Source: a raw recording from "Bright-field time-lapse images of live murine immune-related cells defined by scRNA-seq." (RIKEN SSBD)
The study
The depositors filmed single live mouse cells in bright field, then isolated each with an automated cell picker and assigned its type by single-cell RNA sequencing. One set covers three cell lines (T cell, leukemia, hematopoietic progenitor); the other covers primary peripheral blood mononuclear cells (CD4+ T, CD8+ T and B cells).

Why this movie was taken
It is one of many recordings pairing a cell's appearance over time with its sequenced type, and was not chosen for any event. It shows one primary blood CD8+ T cell. Greyscale transmitted light, one focal plane, Nikon Ti2-E, 20x objective; no fluorescent marker, and brightness is optical contrast that depends on focus. 30 frames, 1 min apart, 0 to 29 min. The single panel is a 32 x 32 µm crop, enlarged 4x (bicubic) from 100 x 100 px (0.08 µm per pixel as shown; original sampling 0.32 µm), with fixed contrast and no frames dropped or averaged. The crop appears re-centred on the cell in each frame (inferred), so travel across the dish cannot be read. No treatment, stimulus or control is recorded; medium, temperature and substrate are unknown.

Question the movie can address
What do the cell's outline, size and internal texture look like over 29 min, and do they change?

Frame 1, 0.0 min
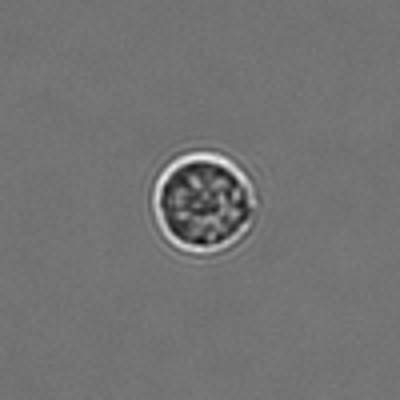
This is a single mouse CD8+ T cell from blood, the lineage that circulates until its receptor meets peptide on MHC class I and can then mature into a killer of infected or tumour cells. In a resting lymphocyte, the nucleus with its dense chromatin fills most of the cell, leaving a thin rim of cytoplasm with a few mitochondria. Beneath the membrane, cortical actin and myosin tension rounds the cell, while short microvilli, too fine to resolve here, sample the surroundings. When such cells polarise to migrate, they form an actin-rich front and a trailing uropod. The recording asks whether this cell's shape, size or texture changes over half an hour without any recorded stimulus.

At the start the cell is rounded and unpolarised, about 8 µm across including its bright refractile edge, which fits a small, probably resting lymphocyte. It has no leading edge or uropod, and the smooth contour suggests an intact membrane. The one irregularity is a gap in the rim beside a tiny bump, perhaps a small protrusion or bleb. The mottled interior probably combines clumped chromatin with overlying organelles, which unlabelled, focus-dependent contrast cannot separate. One frame cannot establish activation state or viability.

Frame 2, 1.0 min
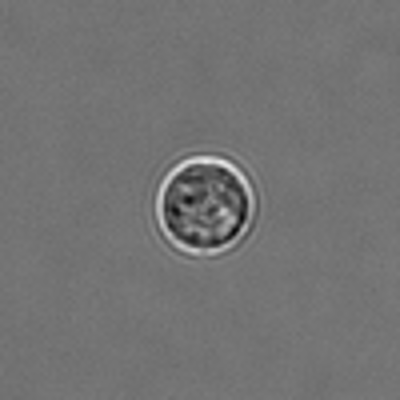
The cell stays rounded and unpolarised while it is displaced by about 7 µm, nearly its own width, judged against a faint background texture that stays fixed around it. A sphere with no front is more likely carried by medium or rolled along the dish than crawling, although stage movement cannot be excluded. In the same minute the irregularity at its edge has gone: the rim is now continuous where it was broken, and the tiny bump is no longer visible, while the diameter is essentially unchanged. A moving cell could have rolled and carried the feature out of view; a faint new dip in the rim, about a quarter turn away, could even be the same spot. Alternatively, a small bleb could have been pulled back: in other cells, the re-formed cortex retracts a bleb within one to two minutes (PMC4632591).

The interior mottling is also rearranged, with two compact dark spots on one side and paler patches opposite. In a stationary CD8+ T cell recorded the same way, the mottling persists from minute to minute, so chromatin and organelles need not reorganise this fast and imaging noise is not enough. Rotation of a loosely attached cell is the more likely cause here, with a focus shift possible. None of this indicates activation or migration.

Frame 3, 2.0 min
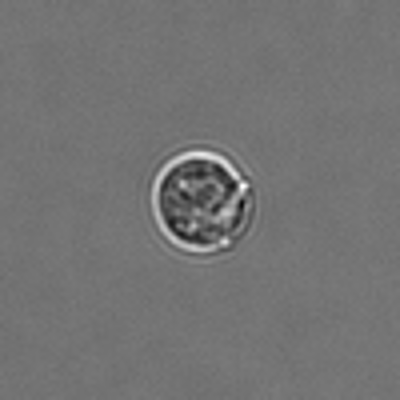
The T cell has changed its surface within a minute, pushing out a broad, shallow protrusion on one side. Two bright, notch-like points about 4–5 µm apart now bound roughly a fifth of the circumference. Between them the thick refractile rim gives way to a fainter outer edge, with a pale line running inward from one notch.

This probably is a bleb: in other cells, membrane peels from the actin cortex and myosin-driven pressure fills the gap with cytoplasm. The pale line could then be remaining cortex, and the straightened flank beside one notch could reflect local contraction. A thin actin-driven lamella is the main alternative, and without an actin marker the two cannot be separated.

The cell's overall size is little changed, so fluid is probably redistributed rather than gained. It is still being displaced, about 5 µm this minute in the same direction as before, so rolling could also have brought an existing fold into view, and the new margin need not be driving the movement, which began when the cell was round. One protrusion does not establish polarity, activation or injury.

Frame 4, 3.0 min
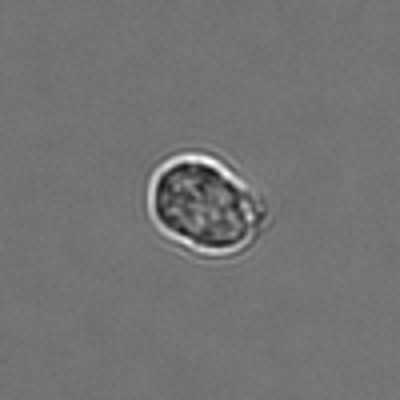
The T cell has broken its round symmetry within a minute, becoming elongated with a small, irregular protrusion at one end. The body is now nearly 10 by 7.5 µm instead of about 8 µm across. Its projected area is about a tenth larger, close to what a sphere gains when drawn out at constant volume, so this looks like reshaping rather than swelling.

The broad protrusion seen a minute ago has given way to a narrower, uneven one on the same side, while thick refractile rim has returned beside it. The cell body has probably filled part of the earlier bulge. One flank is slightly indented and the opposite flank straightened, consistent with actomyosin squeezing the cell's middle and pushing cytoplasm, perhaps the nucleus too, toward that end.

The cell has also nearly stopped, shifting only about 1 µm after 5–7 µm in each of the previous minutes, perhaps because it has caught on the dish. Persistence on one side suggests early polarisation, and the ragged outline makes a single smooth bleb less likely; actin ruffling or clustered small blebs would fit better. Rolling alone is now a weaker explanation, although a flattened cell tipping over could also look elongated. Whether this end is a front or a uropod is unknown, because the remaining shift is no larger than the change of shape itself could give.

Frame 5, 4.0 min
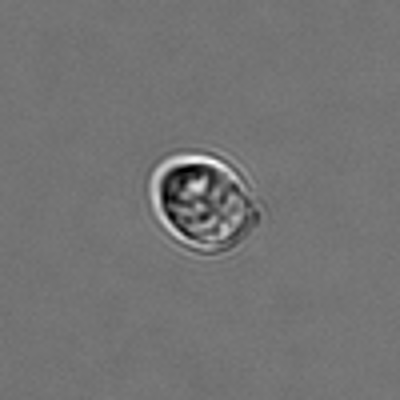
The T cell has relaxed part of its elongation while keeping the same end distinct. The body is now a smoother oval, roughly 9 by 7.5 µm, and the indented flank has filled out, as expected if the actomyosin squeeze at the cell's middle eased and cytoplasm flowed back.

The ragged protrusion has shrunk to a small dark nub, probably partly retracted. Around it, the thick refractile rim has faded along the adjacent flank, where a narrow grey crescent separates the mottled interior from a fainter outer edge. This could be a thin, organelle-poor margin, either a shallow bleb or a spreading lamella; a cell tilting on the dish could also dim the rim on one side.

Activity has stayed on this side for three frames, which modestly strengthens the case for polarity, though not for migration: the cell shifts by less than 1 µm, and not toward the nub. The interior contrast is much coarser, with a bright patch and dark spots; a focus change or rolling explains this more readily than chromatin remodelling within a minute.

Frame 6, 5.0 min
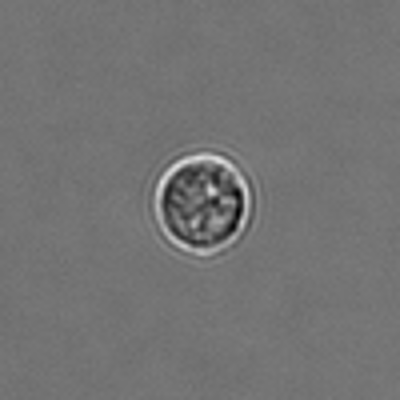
The T cell has rounded up again, losing its nub, its grey margin and most of its elongation within a minute. It now measures roughly 7.7 by 8.3 µm, with a continuous refractile rim, much as at 1 min. The protrusion was probably reabsorbed as the cortex re-formed beneath the membrane, with cortical tension then pulling the cell back toward a sphere. Projected area is back at its 1 min value, after rising by about 15% at the peak of elongation, so the cell again appears to have reshaped without a clear volume change.

An elongated cell standing on end could also look round; its outline should be near 7.5 µm, only slightly smaller than seen, so this is disfavoured rather than excluded. Rolling could also have hidden a small protrusion above or below the focal plane.

This weakens my earlier case for polarity: the asymmetry lasted only about three minutes, fitting a transient burst of blebbing or ruffling better than a stable front and uropod. The return of a smooth, intact-looking contour argues against progressive injury. The finer interior mottling probably reflects rotation or focus.

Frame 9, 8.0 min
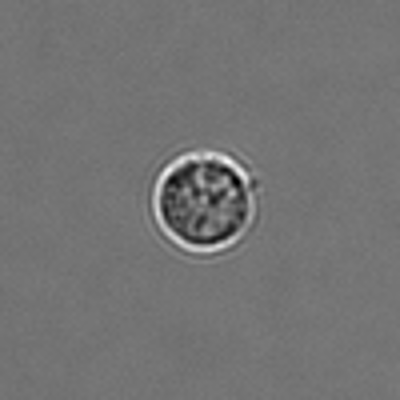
The T cell keeps its body round while small, short-lived irregularities reappear at its surface, so cortical tension seems to hold the overall shape even as local sites change. It stays close to 8 µm across, with no squeezed flank or elongation.

The rim has only a faint dip at 6 min. A bump about 1 µm across appears at 7 min, and by 8 min a smaller one sits about a quarter turn away, beside a thinned stretch of rim. The cell may have retracted one bleb or microvillus-like protrusion and formed another; a faint notch near the first site could be its remnant. A simple turn of the cell in the plane of the dish could also have carried a single protrusion, or an attached vesicle or particle, around the edge, but it should have carried the mottling round by the same quarter turn, and the mottling does not match after such a turn. A tumble out of the plane remains possible.

My idea of a single burst ending at 5 min now looks too simple, because edge irregularities recur. Their shifting position still gives no evidence of a stable front or uropod, and the cell moves less than 2 µm in any of these minutes.

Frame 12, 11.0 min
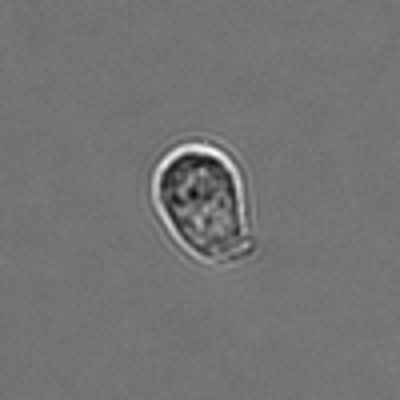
The T cell has abruptly broken symmetry again, this time more strongly than at 3 min. It resorbed or rolled away its last small bump by 9 min and stayed smooth and about 8 µm across through 10 min. Within the next minute it became a teardrop, roughly 10 by 7.5 µm. Its projected area rises by only about 7%, no more than a sphere gains on being drawn out at constant volume, so cytoplasm was probably redistributed by cortical contraction rather than added by swelling.

The cell tapers along nearly straight flanks to a thin flap about 3–4 µm wide that juts past one flank. The flap lacks the body's mottling and thick refractile rim, as expected of a thin, organelle-poor sheet. Its angular edge suggests an actin-driven lamella or ruffle more than a round bleb, though a collapsed bleb or a uropod remains possible.

This second episode points to intermittent polarisation, correcting my emphasis on surface irregularities without shape change. The cell barely moved during the pause and shifts less than 2 µm now, partly because its outline has lengthened, so front or rear cannot be assigned.

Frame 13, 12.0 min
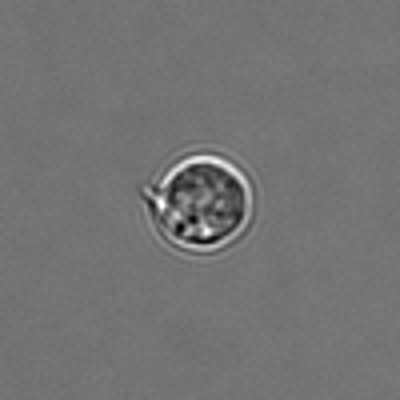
The T cell has pulled its tapered body back into a near-sphere within a minute, but its surface has not become quiet. The body is again 7.7–8 µm across. Its projected area is about a tenth smaller, as expected when an elongated cell rounds at constant volume, so cortical tension probably drew cytoplasm back without much fluid loss.

A thin, pointed protrusion, reaching a little over 1 µm beyond the body, now juts from a gap in the refractile rim, about 135° around the cell from the earlier flap. Its narrow, straight form suits a small actin-supported projection, or a membrane fold seen edge-on, better than a round bleb.

The cell may have resorbed one flap and raised another, or rolled while the original shrank. Two dark interior spots now lie close to the margin on the side of the new projection, but they cannot be matched to spots a minute ago, when the mottling was arranged quite differently, so they neither support nor exclude a turn. This second elongation was even briefer than the first, and still shows no stable polarity.

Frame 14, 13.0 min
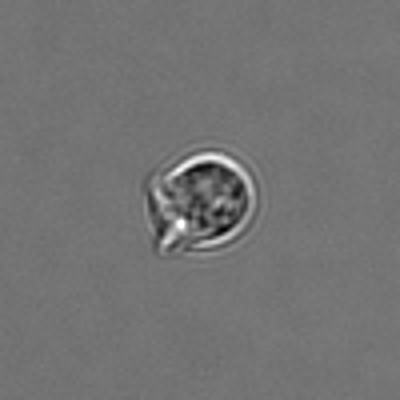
The T cell has widened its protrusive activity within a minute, replacing the single pointed projection with a broad, thin margin on the same side. Two bright ridges about 4–5 µm apart now bound this margin, one near the previous projection and the other a new spike about 2.5 µm long. Between them the thick refractile rim gives way to a faint, flattened outer edge. The body tapers slightly toward this side, while the opposite side stays round and smooth.

The ridges are probably folds or edges of an actin-supported sheet, with the cortex pulling cytoplasm toward its base. The straight spike and angular outline fit a lamella or ruffle better than a round, pressure-driven bleb, although the paired points at 2 min looked similar and I read those as a bleb. A sheet turning in view as the cell rolls could also expose the second ridge.

I was too quick to call the second episode brief: protrusion has now lasted three frames. The cell is displaced by less than 1 µm meanwhile, so this is protrusion without clear travel, and lasting polarity remains unproven.

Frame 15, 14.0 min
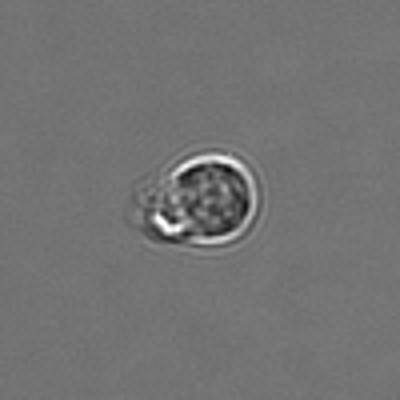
The T cell has extended its thin margin into a broad bulge, dividing itself into a round body and a lobe of probable cytoplasm. The lobe is about 5 µm wide at its base and reaches roughly 2.5 µm out, making the cell about 10 µm long, while the body has narrowed to about 7.5 µm. This again fits cytoplasm moving into a protrusion rather than swelling. The nucleus probably stays in the round, thick-rimmed part.

The spike has given way to a bent bright ridge along one flank, probably a membrane fold or ruffle; beside it the lobe is faint, uneven and speckled. A plain thin sheet, my reading at 13 min, now looks incomplete: the speckles could be organelles entering the lobe, small ruffles or clustered blebs.

Protrusion has held this side for three frames, strengthening the case for temporary polarity. The lobe could be a front or an organelle-rich uropod; because the cell moved only about 0.3 µm this minute, the shape alone cannot decide.

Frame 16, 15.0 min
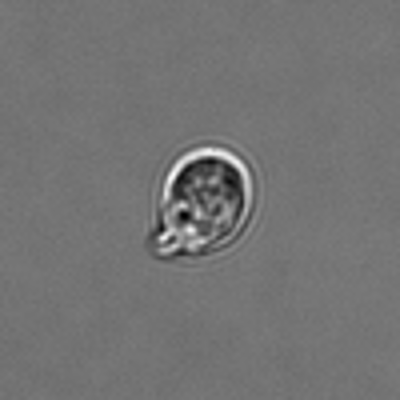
The T cell has drawn most of its broad lobe back into the body, leaving a compact knob about 2 µm wide that juts roughly 1.5 µm beyond the contour. The neck between body and lobe has gone, and the cell is now a teardrop a little over 10 µm long, so cytoplasm has probably flowed back as cortical contraction gathered the membrane into folds. The knob's two short, parallel bright ridges fit such folds or a ruffle.

The protrusion's axis has shifted by about 25–30°, toward the side that carried the bent ridge. That part may have persisted while the speckled part withdrew, or the whole cell may have turned.

A dark spot about 1 µm across, partly ringed by brighter contrast, now lies near the knob's base. It could be a vesicle, an organelle cluster or a surface pit between folds. Organelles gathering behind the knob would suit a uropod, but this image cannot identify them. Asymmetry has now lasted five frames, so this polarisation outlasts the first, though its direction is still unstable.

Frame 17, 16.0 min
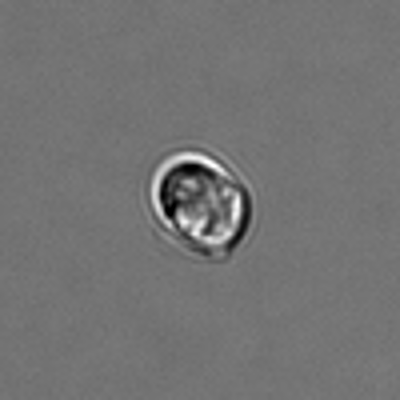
The T cell has absorbed its compact knob within a minute but stayed polarised, now as a smooth oval about 9 by 7.5 µm with nearly straight flanks. The ridges have merged into the contour, leaving only a pale bump about 1 µm wide at one corner, possibly the knob's remnant. Cortical tension probably drew the folded membrane in while lateral contraction kept the body elongated.

The distinctive end now lies roughly 120° from the knob. It is broad and blunt, and a bright inner arc bounded by a dark band replaces the thick refractile rim there. This could be a thin cytoplasmic margin spreading in place of the knob, or that end tilted to another height, since focus alone can reverse edge contrast. The cell shifted nearly 2 µm toward the blunt end, which would suit a new front, but withdrawing a protrusion from the other side also moves the cell's centre this way. Either a new protrusion or whole-cell turning could explain the change of end.

The dark spot cannot be traced, weakening my suggestion of organelles gathered behind a uropod. Asymmetry persists for a sixth frame, but without a fixed axis that would indicate sustained migration.

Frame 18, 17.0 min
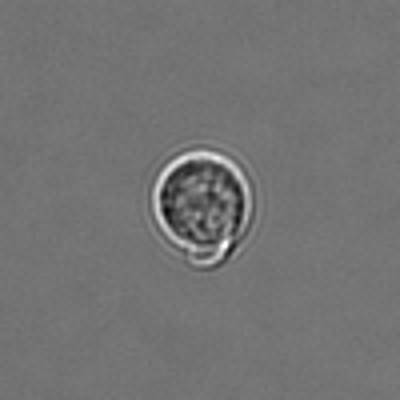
The T cell has rounded its body again within a minute while keeping one local protrusion, so the cortex seems to have regained even tension everywhere except at one weak or active site. The body is close to 8 µm across with refractile rim around most of it. A smooth cap about 3.5 µm wide now reaches roughly 1.3 µm beyond it, close to where the pale corner bump lay at 16 min, so that bump may have enlarged.

The cap has a rounded outer edge and a clear interior, and a pale line still crosses its base. This suits a bleb, with membrane lifted off remaining cortex and filled by organelle-poor fluid, better than the earlier angular flaps did. A curled membrane fold, suggested by the bright point at one side, remains possible.

The blunt end regained an ordinary rim as the coarse interior contrast became finer, so tilt or focus now explains it better than the spreading margin I proposed. Protrusion continues, but whole-cell elongation has largely relaxed.

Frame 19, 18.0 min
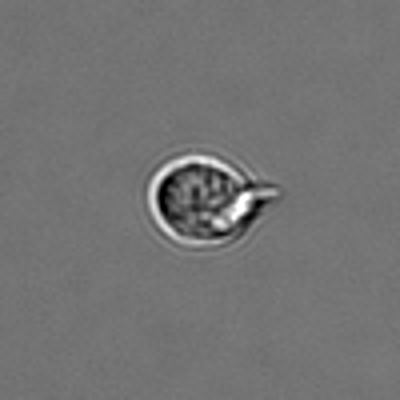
The T cell has replaced its smooth cap within a minute with a bright, folded ridge and a thin spike, tapering its body toward them. The body is now about 8.4 by 7.2 µm, and the spike reaches roughly 2 µm beyond it. Lateral contraction probably redistributed cytoplasm toward this side again, with no sign of swelling.

The ridge, about 3.5 µm long, slants inward over the body, with a dark band and a faint outer edge beyond it. It is probably a membrane fold or ruffle seen steeply, and the straight spike could be its edge-on margin or an actin-supported projection. The bright point beside the cap may have been this fold's beginning, so my bleb reading at 17 min now looks less secure, though a bleb could have collapsed into folds.

The active site lies roughly 60–90° from the cap. Rolling or a new protrusion could explain that. The ridge-and-spike form resembles 12–14 min, suggesting the same kind of activity is recurring, still without a fixed axis.

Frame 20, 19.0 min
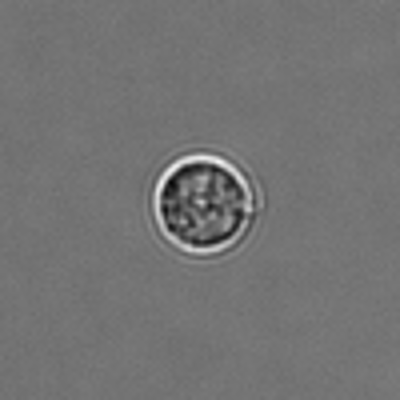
The T cell has rounded up within a minute, taking in its folded ridge and spike and ending about eight minutes of repeated protrusion. It is again close to 8 µm across, with thick refractile rim almost all the way around. Cortical tension probably evened out and drew cytoplasm back toward a sphere, with no clear volume change. The extra membrane need not be lost: in other lymphocytes, microvilli and fine surface folds, too small to resolve here, store it.

A narrow break in the rim, with a faint short arc just outside, lies within about 30° of the spike's former base. It is probably the remnant of that protrusion, which favours local retraction over a large in-plane turn. A spike tipped above or below the focal plane could still be hidden.

Rapid recovery of a smooth contour, as at 5 min, again suggests reversible cortical activity rather than progressive injury, and bursts of asymmetry separated by rounding rather than sustained polarity.

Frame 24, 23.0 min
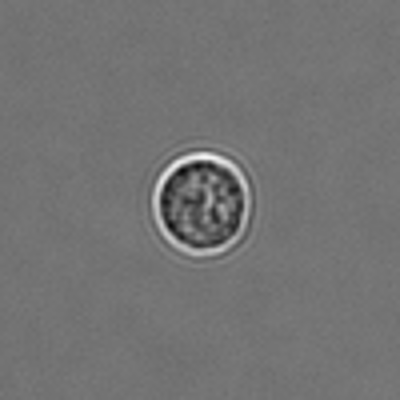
The T cell spends these four minutes settling into a smooth sphere, its surface activity fading in steps rather than stopping at once. At 20 min the body is round, but a pale arc about 4 µm long runs just inside one flank to a bright point at the edge, with a thinner rim outside it. This is probably a membrane fold lying back against the body, or a shallow bleb with old cortex beneath it. By 21 min the arc is gone, leaving a slightly angular outline and a small nick far around the rim. I therefore placed the end of the second burst slightly too early at 19 min.

At 22 and 23 min the rim is continuous and the cell about 8 µm across, so cortical tension now appears nearly even, with no sign of volume change. The mottling still rearranges each minute, even without visible protrusions. The cell moves only about 1 µm a minute and makes no net progress, so rolling along the dish is too slow to explain this; turning on the spot, organelle movement or focus drift fits better. From 22 to 23 min the pattern partly matches itself after a turn of about 25°, though such matches are only a little above chance. Two quiet frames cannot distinguish lasting rest from another pause, like that at 9–10 min.

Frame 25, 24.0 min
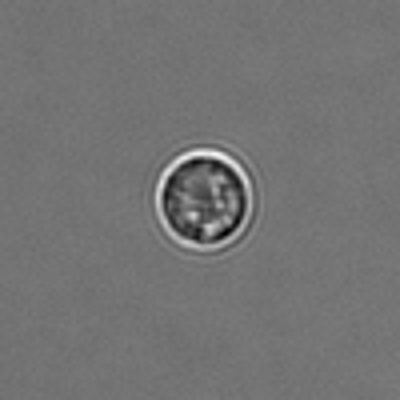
The T cell stays round for a third frame, so its cortical tension still looks nearly even and the pause now outlasts the one at 9–10 min. The rim is continuous, with no protrusion or flattened flank. The outline is about 8 µm across, within 1–2% of a minute ago, so there is no evidence of a volume change. A very slight kink in the rim could be a small fold or local cortical pull, but it is no larger than ordinary frame-to-frame variation.

The interior has changed more than the surface: fine mottling has given way to a smoother grey area partly bordered by an arc of bright patches. The smooth area could be part of the nucleus, with organelles crowded in the cytoplasm beside it, as the cell turns to show a different face. A focus shift could produce similar coarsening, as it may have at 4 and 16 min, but the rim is as bright and thick as a minute ago, which makes a large focus change less likely here. None of this shows nuclear remodelling or activation.

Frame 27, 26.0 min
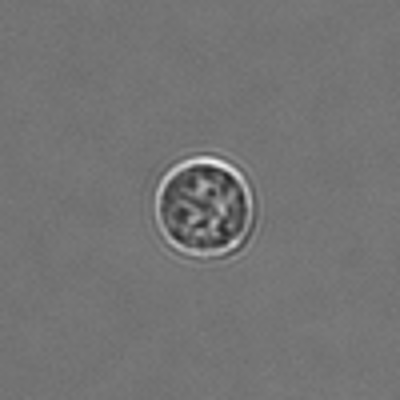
The T cell stays round, smooth and about 8 µm across through 25 and 26 min, so it has now gone five frames without a visible protrusion, its longest pause so far. Cortical tension probably still balances internal pressure evenly, with any excess membrane held in folds too small to see. A pinpoint nick in the rim at 25 min is gone a minute later. It is near the sampling limit and cannot be taken as renewed edge activity.

The cell's hold on its place has changed, however. After 23 minutes of small back-and-forth steps of about 1 µm, it is displaced by about 5 µm between 25 and 26 min relative to the fixed background texture, in the general direction it took at the start. A round cell with no front is probably being carried by medium or rolling after its contact with the dish loosened, although stage movement cannot be excluded.

The smooth grey area at 24 min gives way to fine mottling, then to coarser dark spots and pale strands, and the rim is dimmer at 26 min. A cell that lifts slightly as it comes free would shift focus and turn, which would explain both. The smooth area lasted only one frame, which weakens my suggestion that it was the nucleus. The stable outline gives no sign of swelling, shrinkage or injury, though another burst could still follow.

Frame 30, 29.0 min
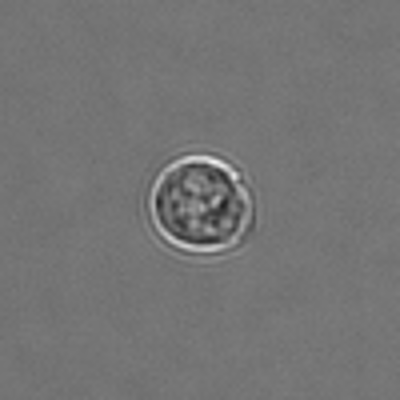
The T cell is now being carried across the field, moving about 27 µm in three minutes relative to the fixed background texture, and near the end it breaks its longest pause with a broad, shallow bulge on one flank. Its path keeps the direction taken at the start and at 26 min, and it moves while almost perfectly round, so passive drift or rolling after loosening from the dish is more likely than crawling. Other T cells filmed on different plates drift roughly the same way, which points to a shared cause such as flow, tilt or stage movement.

At 27 min a small nick appears with thinner rim beside it. By 28 min the contour is almost smooth again, with only tiny breaks, so the nick may have been a forerunner or ordinary variation. By 29 min a bright step opens near the nick's earlier position, and a thinner rim bows out over about 5 µm of the edge. The bulge resembles the one at 2 min, which also arose while the cell was being displaced and came before elongation. It could be a shallow bleb, with membrane lifted from the cortex, or the base of a thin lamella; rolling could also expose an existing fold.

The cell remains about 8 µm across; its outline is a few percent smaller than at 23–24 min, but the rim has dimmed too, so focus explains this as well as shrinkage. Over 29 min, size stays nearly constant while shape alternates between rounding and brief asymmetry, consistent with reversible cortical activity. Neither activation nor active migration can be established, and whether this bulge starts a third burst is unknown.

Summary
This blood CD8+ T cell kept returning to a near-sphere about 8 µm across, interrupted by bursts of protrusion. In other lymphocytes, cortical actomyosin tension rounds the cell, local cortical weakening allows blebs, and actin polymerisation pushes out sheets and spikes. The same machinery probably acts here, but none of it is labelled.

The cell bulged at 2 min, elongated at 3 min and was round by 5 min. Small edge bumps appeared at 7–8 min, followed by a smooth pause at 9–10 min. A longer burst began at 11 min with a teardrop shape and thin flap. It included a broad, speckled lobe at 14 min, a smooth cap at 17 min and a folded ridge with a spike at 18 min, with brief rounding of the body at 12 and 17 min. The cell rounded at 19 min, leaving a surface fold at 20 min and a nick at 21 min. It stayed smooth through 26 min, nicked slightly at 27 min and bulged again at 29 min. Each full protrusion was withdrawn within minutes, with no sign of progressive injury.

Although the crop follows the cell, a faint fixed background texture reveals its travel. It moved 5–7 µm a minute until 2 min, stayed within a few micrometres until 25 min, then moved 5–10 µm a minute to the end in the same general direction. It travelled while nearly round, and three of five other T cells examined, on different plates, drifted the same way, so this was probably passive drift or stage movement. The two main bursts unfolded while the cell was held in place.

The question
The movie answers this partly. Outline is answered clearly: it changes reversibly between round (5, 10, 23–26 min) and asymmetric (3, 11, 14, 18 min). Size shows no clear sustained trend: the round cell stays near 8 µm across, and the most elongated forms, near 10 by 7.5 µm, have a projected area about a tenth larger, as geometry predicts at constant volume. One focal plane cannot measure volume, and a few percent decrease at the end coincides with a dimmer rim, so focus could cause it. Texture is mottled and typically no more alike from one minute to the next than between distant times, even when the outline is still (24–26 min), whereas in a stationary CD8+ T cell recorded the same way it persists. Turning of a loosely held cell is probably the main cause, with organelle movement and focus contributing; from 2 to 25 min the cell moved too little to be rolling along the dish. The frames do not establish activation, active migration or what is typical of CD8+ T cells; the few others examined ranged from nearly still to persistently polarised.

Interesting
First, protrusion came in bursts separated by rounding, without any recorded stimulus. The cortex may be intermittently excitable, or handling, temperature or contact with the dish may provoke it; the first elongation came just as the cell stopped drifting. I am confident of the pattern in this cell, but two complete bursts cannot define a rhythm, and the cell was also quiet for several minutes while held. Longer recordings of many cells, with calcium and myosin reporters under controlled adhesion and flow, would test it.

Second, smooth bulges (2, 17 min) and folded ridges with spikes (12–14, 18 min) occurred in the same cell. It may switch between pressure-driven blebs and actin-driven sheets, or one structure may be turning in view. Such a balance is plausible: lowering Arp3 in mouse CD8+ T cells disrupts lamellipodia and favours blebs (PMC7028084). My confidence for this cell is low to moderate. Fast three-dimensional imaging of membrane and F-actin, with Arp2/3 or myosin II inhibition, could separate these.

Third, the protrusions at 14 and 18 min lie on nearly opposite sides while the cell stays in place. It may lack a stable polarity axis, or may be turning on the spot because it is weakly attached. Another CD8+ T cell in the set mostly kept a knob at its trailing end as it travelled, so a lasting axis is possible under similar recording. The shift is clear but its cause is not. Surface-bound beads would report rotation, and an ICAM-1 and chemokine substrate would test whether adhesion and guidance stabilise one front, as CCL21 does for polarity in naive T cells (PMC10562802).

